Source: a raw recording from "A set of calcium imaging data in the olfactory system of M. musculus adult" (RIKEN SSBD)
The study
The dataset is in vivo two-photon GCaMP imaging of the adult mouse olfactory system (sensory neuron cell bodies, their axon terminals in glomeruli, and mitral/tufted cells), comparing activity during nasal airflow and during odors at several dilutions.

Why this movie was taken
It is one of many odor trials, not chosen for what it shows, and may be uneventful. A living, tracheotomized mouse expresses GCaMP3 in mitral/tufted cells of the olfactory bulb (dendrites in glomeruli, inferred). Odor: guaiacol 1:1000 (inferred from the file label), for 12 s. Stimulus times are not recorded; onset at about 55 s is inferred, so the end would be about 67 s. Artificial sniffing, one cycle per 0.6 s (inferred). Both panels show the same 398 x 24 µm strip, 0.66 µm per pixel. Top: gray fluorescence, lightly smoothed. Bottom: dF/F against the mean of 48-53 s, 4 µm blur: black no change, red +30%, yellow +80%, white +150% or more, blue -25%, cyan -50%. 259 frames, 0.108 s apart, each the mean of 3 scans, from 48.0 to 75.9 s of an 81 s recording. No motion or bleaching correction; no structure is labelled.

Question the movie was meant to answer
Does mitral/tufted cell calcium change around the odor exposure and with the sniff cycle, and if so where, when and in which direction?

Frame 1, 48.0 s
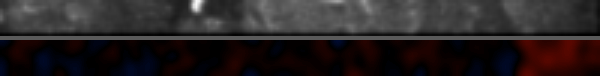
Mitral and tufted cells, the output neurons of the olfactory bulb, carry GCaMP3, so this strip probably shows their apical dendritic tufts packed into glomeruli. Each glomerulus gathers axons from sensory neurons sharing one odorant receptor. Those axons release glutamate onto the tufts, while periglomerular and granule cells inhibit the circuit, so output calcium can rise or fall. Receptor neurons are known to respond to airflow as well as odorants, which can lock bulb activity to the sniff. Here artificial sniffing paces the nose about every 0.6 s, and guaiacol should arrive near 55 s, testing which glomeruli respond and how.

The bulb is now in its pre-odor state. Resting GCaMP3 fluorescence outlines several broad, rounded neuropil domains separated by darker gaps, likely glomeruli, plus one small, intense body that may be a tufted cell soma or thick dendrite. Most domains sit near their own baseline with only patchy, noise-like deviations. One domain, cut off by the end of the strip, stands roughly 5-10% above its 48-53 s mean across its whole visible width, with a fairly sharp border. Its tufts thus appear to share a small calcium rise without odor, perhaps driven by airflow or spontaneous bursting; a single frame cannot tell which.

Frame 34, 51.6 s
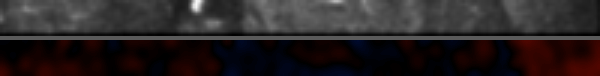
Still before the inferred odor onset, the tufts in the cut-off end glomerulus already follow the artificial sniff. Their calcium rises and falls about every 0.6 s, from troughs 5-7% below its mean to peaks 3-8% above it, and the 51.6 s level is simply one of the larger peaks. A rhythm at the sniff rate with no odor present points to airflow-driven receptor input; mechanically sensitive receptor neurons are a likely source, though trace odor in the air stream cannot be excluded. In other mice most sensory axon glomeruli also lock to the sniff (PMC7378796).

The other tufts follow much more weakly: the smaller domain next to the cut-off one swings by about 1-2%, and the domain at the far end by less than 1%. Airflow sensitivity thus differs strongly between glomeruli.

In the large central domain, a thin process, probably a dendrite, dims slightly around 48.6-49.7 s, brightens by up to about 13% at 50.4-51.0 s and then fades. The tissue around it barely moves sideways, so brief local activity is likely, although a small change of focal depth could contribute.

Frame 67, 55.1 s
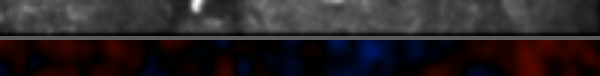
The tufts of the cut-off glomerulus keep following the sniff without odor. Peaks of about 4-8% recur at 52.1, 52.7, 53.3, 53.9-54.1, 54.6 and 55.1 s, each separated by a dip to 3-7% below the mean, so the same airflow cycle drives them throughout. The 55.1 s peak is strongest along the inner border, where it reaches about 9%. It coincides with the inferred odor onset but is no larger than its predecessors, so it needs no guaiacol. Cycle height varies, with 54.0 s almost missed, so the coupling is not perfectly steady. The shared rise fits common receptor input; electrical coupling between tufts, known from other work, could help synchronize them.

The large central glomerulus stays within a few percent of rest. Its small mean changes tend to run opposite to the cut-off glomerulus within the sniff, by only about 1%, which could be weak sniff-paced inhibition but is too small to claim. Its thin process dims, brightens briefly near 53.6 s and dims again by 55.1 s, another short local event rather than a trend. The other domains show no larger response.

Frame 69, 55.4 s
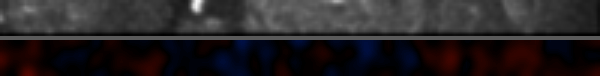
No odor response has begun by 55.4 s. The weak calcium rise in the tufts of the cut-off end glomerulus slips away instead of building, as it has in each earlier sniff cycle. At 55.1-55.2 s most of its visible width was slightly raised, by about 4-6%; by 55.4 s the outer part is at or just above baseline, and only a faint elevation remains along the inner border and in the neighbouring neuropil.

The interval is about half a sniff cycle, and the fall has the size and timing of the falling phase of the preceding cycles. The tufts are therefore most simply relaxing between airflow-driven inputs, and the 55.1 s rise was the last airflow cycle rather than the start of a guaiacol response. The large central glomerulus keeps its shifting, slightly low patches, giving no clear sign of inhibition. Guaiacol may not yet have reached the receptor neurons, since valve and nasal delays are unknown and the onset time is inferred.

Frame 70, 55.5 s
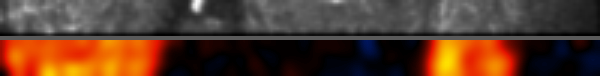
Two glomeruli now switch on almost together, in what is probably the first guaiacol response. Within one 0.11 s frame, calcium in their mitral and tufted tufts jumps to roughly 40-80% above rest, well beyond the earlier swings. One is the broad domain at the far end of the strip. The other, smaller and slightly stronger in places, adjoins the fluctuating cut-off glomerulus. That glomerulus stays near baseline, as do the large central one and the small intense body.

The rise fills each domain and stops at its border, as expected if receptor axons drive all of its tufts at once. So steep a rise, despite GCaMP3's slow kinetics, suggests a synchronous burst, probably set off by the first odor-laden inhalation reaching receptors sensitive to guaiacol. Its timing fits: it comes just as the next airflow-driven rise was due, about one third of a second after the 55.1 s airflow peak. A focal shift is unlikely, since intervening structures hold steady. Which glomerulus led cannot be resolved, and no inhibition is clear.

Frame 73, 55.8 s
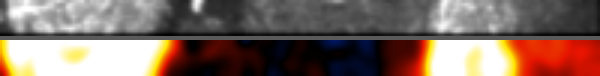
The two responding glomeruli drive their mitral and tufted tufts close to the top of this calcium rise, while the cut-off end glomerulus joins late and more weakly. The first two climb past 100% by 55.6 s and reach about 150% over most of their area by 55.7 s. Their raw fluorescence then adds only a little by 55.8 s, so the fast phase lasts about half a sniff cycle, consistent with one odor-laden inhalation. Smaller rises in interior patches may reflect a lower density of active tufts.

The cut-off glomerulus goes from baseline at 55.5 s to about 7%, then 18%, then roughly 30% at 55.8 s, as its neighbour levels off. That is several times its airflow-driven swings of 5-8%, so a burst at the usual airflow strength cannot explain it. Its lag and even spread argue against stray light from the neighbour, although its dimness would exaggerate contamination. Its receptors may bind guaiacol less well, or be driven later in the inhalation.

The large central glomerulus stays near rest with shallow low patches, so the response remains selective, and inhibition is not established.

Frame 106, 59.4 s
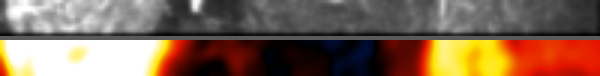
The guaiacol response now pulses with the sniff, each glomerulus at its own phase. The far-end glomerulus refills to about 148%, where the display tops out, and sinks to about 125-130% once per 0.6 s cycle, so its tufts receive a fresh burst with every inhalation. The cut-off one swings between roughly 18-25% and 33-42%. The smaller one peaks about 0.1 s before the far-end one, and the cut-off one about 0.06 s after it; before odor the smaller and cut-off ones peaked nearly together, so the odor shifts when in the sniff each fires.

The two strong glomeruli also part ways. The far-end one holds its mean. The smaller one stays high until about 57.3 s, then falls steadily, averaging about 80% over the last cycles (peak 97% at 59.2 s, trough 72% at 59.0 s), with no pause. Receptor adaptation, depressed release or growing local inhibition could weaken its drive. A focal shift is unlikely, since other domains hold steady.

The cut-off glomerulus keeps its mean near 26-31% while its neighbour declines, which weakens both the stray-light and spontaneous-burst explanations. The large central glomerulus stays within a few percent of rest. Its thin process is 3-5% low, but that is its quiet level before odor too, so it does not show inhibition.

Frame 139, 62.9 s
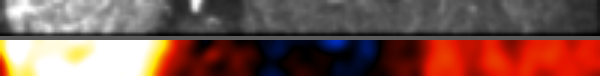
The smaller responding glomerulus keeps losing calcium signal while guaiacol should still be flowing. Sniff by sniff its tufts peak at 84% (59.8 s), 67% (60.4 s) and 52% (61.0 s), and by 62.9 s they swing only between about 26% and 31%. The fall is smooth and slowing, with no plateau on the way. Receptor adaptation, depressed axon release or growing periglomerular inhibition could withdraw drive; in anesthetized mice, habituation of glomerular responses after long odor exposure was traced largely to weaker receptor input (PMC4585128). The remaining sniff ripple shows that some input persists.

The cut-off glomerulus follows the sniff between roughly 17% and 38% with an unchanged mean near 26%, further evidence that its signal is its own. The far-end glomerulus still refills to about 145% each cycle, but its troughs deepen from about 123% to 111%, a slow weakening. Fading therefore differs between glomeruli, arguing against bleaching or a general loss of odor delivery.

The large central glomerulus as a whole stays at rest. Only the bright process at the strip's edge darkens, to about 5-6% below baseline by 62 s, which could be local inhibition or slight focal drift.

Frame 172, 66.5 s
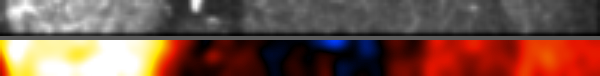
The glomeruli keep adapting at different rates as the inferred end of guaiacol approaches, and the cut-off glomerulus now overtakes its once stronger neighbour. The smaller responding glomerulus settles at about 20%, with a sniff ripple of only 15-25%. The cut-off one does the opposite: its sniff swings grow to 22-46% and its mean creeps up from about 26% to 34%. Its rising calcium probably reflects receptor input that does not adapt, or slowly facilitates, and makes spillover from the fading neighbour untenable as the main source. In other mice, glutamate input to the tufts likewise adapts in some glomeruli and builds up in others during one odor (PMC8059884).

The far-end glomerulus remains strongly sniff-driven, but its peaks ease to about 135-142% and its troughs to 98-106%, so the tufts refill a little less fully and relax further between inhalations. A slow loss of drive is likely, though mild bleaching could contribute.

The low patches in the large central glomerulus persist in nearly fixed places, strongest around the bright process at the strip's edge, about 7% below baseline, while the domain's mean stays at rest. That is less like inhibition of the whole glomerulus than suppression of particular dendrites or slight focal drift.

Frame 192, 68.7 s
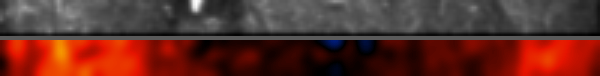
The far-end glomerulus loses its drive, probably because guaiacol has left the nose. Its last full sniff peak, about 135-138%, comes at 67.1-67.2 s; the refill due near 67.8 s does not come, and calcium falls to about 80% by 67.6 s, 50% by 67.9 s and 36% by 68.2 s. The signal halves in about half a second, fast enough to show that the earlier plateau needed fresh input every sniff. A small peak of 46% returns at 68.4 s before 34% at 68.7 s, so weak sniff-paced input remains rather than a purely passive decay. The timing supports the inferred offset near 67 s, and fixed landmarks stay in place, so focal drift is unlikely.

The smaller responding glomerulus follows the sniff weakly, between about 16% and 22% until 67.5 s. It then sinks to 9% at 68.0 s, recovers to 21% at 68.2-68.3 s and dips to 11% at 68.7 s. The cut-off glomerulus keeps swinging between about 24% and 46% and has not switched off, so its drive outlasts that of the far-end one.

In the large central glomerulus the low patches shrink, leaving mainly those near the edge process. That partial recovery argues against bleaching and mildly favours odor-linked inhibition.

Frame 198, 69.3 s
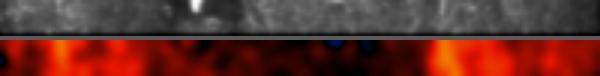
The smaller responding glomerulus suddenly fires again, although guaiacol has probably gone. Calcium in its mitral and tufted tufts jumps from about 11% at 68.7 s to 32% at 68.8 s and nearly 60% at 68.9 s, then falls to roughly 31-37% by 69.2-69.3 s. The rise stops sharply at its inner border and exceeds 100% along the bright process there, which lights up in place, so focal drift is unlikely.

The rise and fall last about one sniff, and the peak follows the weak 68.3 s one by one cycle, so this is a sniff-paced input that has abruptly become three times larger. The same glomerulus restarts at 68.8-68.9 s in three other guaiacol trials of this strip, about 1.5 s after the far-end glomerulus begins to fall, so a chance spontaneous burst is unlikely and a link to the end of the odor is likely. Guesses include rebound from inhibition, receptor neurons recovering as residual guaiacol thins, or recovered sensitivity to airflow.

The cut-off glomerulus, at about 20-27%, does not share the burst, and the far-end one shows only a small sniff peak of 37%. The central glomerulus is slightly lower while the smaller one peaks, by only 1-3%, too little to establish lateral inhibition.

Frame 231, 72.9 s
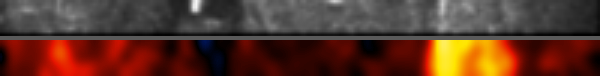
The smaller responding glomerulus turns its second activation into a train of sniff-paced bursts, several seconds after guaiacol should have gone. Its tufts peak at 85% (69.5 s), 96% (70.1-70.2 s), 106% (70.7 s) and 113% (71.9 s), with troughs between that rise from 44% to about 68%, so the response builds over five or six inhalations and then levels off. Each cycle brings new calcium entry, which rules out a slowly decaying remnant. Before odor, airflow alone moved this glomerulus by only 1-2%, so plain airflow at its former strength cannot explain it. Rebound as inhibition lifts, or receptor neurons driven by thinning residual odor after recovering from adaptation or depolarization block, are guesses.

The cut-off glomerulus meanwhile sinks gradually, its cycle mean falling from about 21% to 10%, with smaller sniff swings. Late loss of odor drive, or inhibition from its reactivated neighbour, could explain that. The far-end glomerulus hardly declines, pulsing between about 17% and 36%, so weak sniff-paced drive persists there too.

The central glomerulus averages about 2-4% above rest, so its earlier local dimming was reversible, not bleaching. It rises to 5-7% when the smaller one is near its trough and returns close to rest when that one peaks. The opposite phase would suit sniff-paced inhibition, but so small a change does not prove it.

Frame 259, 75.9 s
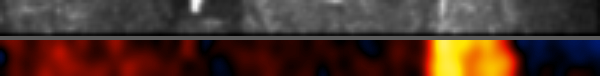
The smaller responding glomerulus keeps firing with every sniff, well after guaiacol should have cleared. Its tufts peak at about 116% near 73.1, 73.7 and 74.3 s, then 108% at 74.9 and 75.6 s, with troughs of 64-74%. The drive is therefore steady and only slightly weaker at the end, with no new pulse. The far-end glomerulus pulses too, its sniff peaks shrinking from 29% at 73.8 s to 21% at 75.6 s. It peaks later in the sniff than the smaller one, by about 0.13 s, so both are paced through the nose but at different phases. Residual odor or altered airflow sensitivity could supply such drive.

The cut-off glomerulus instead loses its elevation, its cycle mean falling from about 10% to zero by 75.4 s. It ends about 3% below its mean, no lower than its pre-odor troughs, so it has returned to baseline. Yet its sniff swings are now only about a third of their pre-odor size. Adaptation of its receptor neurons or lateral inhibition from its active neighbour could blunt its airflow response.

The central glomerulus slips from 3-6% above rest to about 2% below it at 75.0-75.6 s and then recovers, without following any change in its neighbour's steady rhythm. Inhibition remains unproven.

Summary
Mitral and tufted cells extend apical dendrites into glomeruli, where receptor-neuron axons excite them and local interneurons restrain them; GCaMP3 reports the resulting calcium. From 48.0 to 55.4 s, the cut-off end glomerulus followed the 0.6 s artificial sniff with swings of about 5-8% around its mean; its neighbours did so far more weakly. At 55.5 s the far-end glomerulus and a smaller one beside the cut-off glomerulus switched on together, reaching about 150% by 55.7 s, probably with the first guaiacol-laden inhalation. The cut-off glomerulus followed, peaking near 42% at 56.4 s.

All three then pulsed with every sniff but diverged in strength. The smaller one faded smoothly, averaging about 80% at 59-60 s and 20% by 66 s. The far-end one stayed strong, with slowly deepening troughs, until 67.2 s, then fell to about 35% by 68.2 s, as expected when odor drive ends. The cut-off one held and even grew slightly, then drifted back to baseline between about 68 and 75 s. The smaller glomerulus restarted at 68.8 s as a train of sniff-paced bursts, peaking at 106-116% from 70.7 s and still active at 75.9 s. The large central glomerulus stayed within a few percent of rest.

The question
Yes, on both counts. Around the inferred exposure, calcium rises: 55.4 s shows no response, 55.5-55.7 s the steep onset in two glomeruli, and 55.6-56.4 s the weaker, later rise in the cut-off one. The far-end glomerulus's fall from 67.2 s supports offset near 67 s, although stimulus times were not recorded. Three other guaiacol trials of the same strip repeat the onset, the fading, the offset and the restart within about 0.1 s, but no blank trial was available.

Calcium also changes with the sniff cycle. Before odor (48-55 s) it does so clearly in the cut-off glomerulus and faintly in the other two. During odor, for example 56-60 s, the far-end glomerulus dips and refills once per cycle; the smaller one peaks about 0.1 s before it and the cut-off one about 0.06 s after it, an order that repeats in the other trials. From 68.9 s the smaller one swings between about 65% and 115% each sniff. Without a recorded airflow trace, the phase relative to inhalation is unknown. Decreases are not established: the central glomerulus changes by only a few percent, roughly opposite to the sniff-driven peaks of its neighbours, and only small processes within it dip by 5-7% during odor.

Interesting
1. The smaller glomerulus restarted about 1.5 s after the far-end one began to fall, in every trial examined. It is sniff-paced and far larger than its pre-odor airflow response, so neither a chance burst nor unchanged airflow sensitivity explains it. Rebound from inhibition, or receptor neurons recovering from adaptation or block as residual odor thins, could. I am confident of the event and its timing, not of the cause. Imaging the receptor axon terminals of this glomerulus, with blank trials and with airflow stopped after offset, would separate these.

2. Strongly activated glomeruli adapted differently: the smaller one faded within about 6 s while the far-end one kept firing each sniff and the cut-off one grew. Receptor adaptation, transmitter depletion or local inhibition could differ between them. I am confident of the difference, though saturation of the display or GCaMP3 could hide some decline in the far-end one. Imaging axon terminals and tufts together across dilutions, with and without GABA blockers, would test this.

3. Odor shifted the timing of the sniff response: the smaller and cut-off glomeruli peaked nearly together before odor and about 0.15 s apart during it. After odor the cut-off one returned to baseline with its airflow swings cut to about a third. I am confident of the order, less of its cause, because calcium kinetics and saturation also move peaks. Recording sniff phase with faster indicators or spikes, and silencing the neighbour's input, would distinguish receptor timing from lateral inhibition.

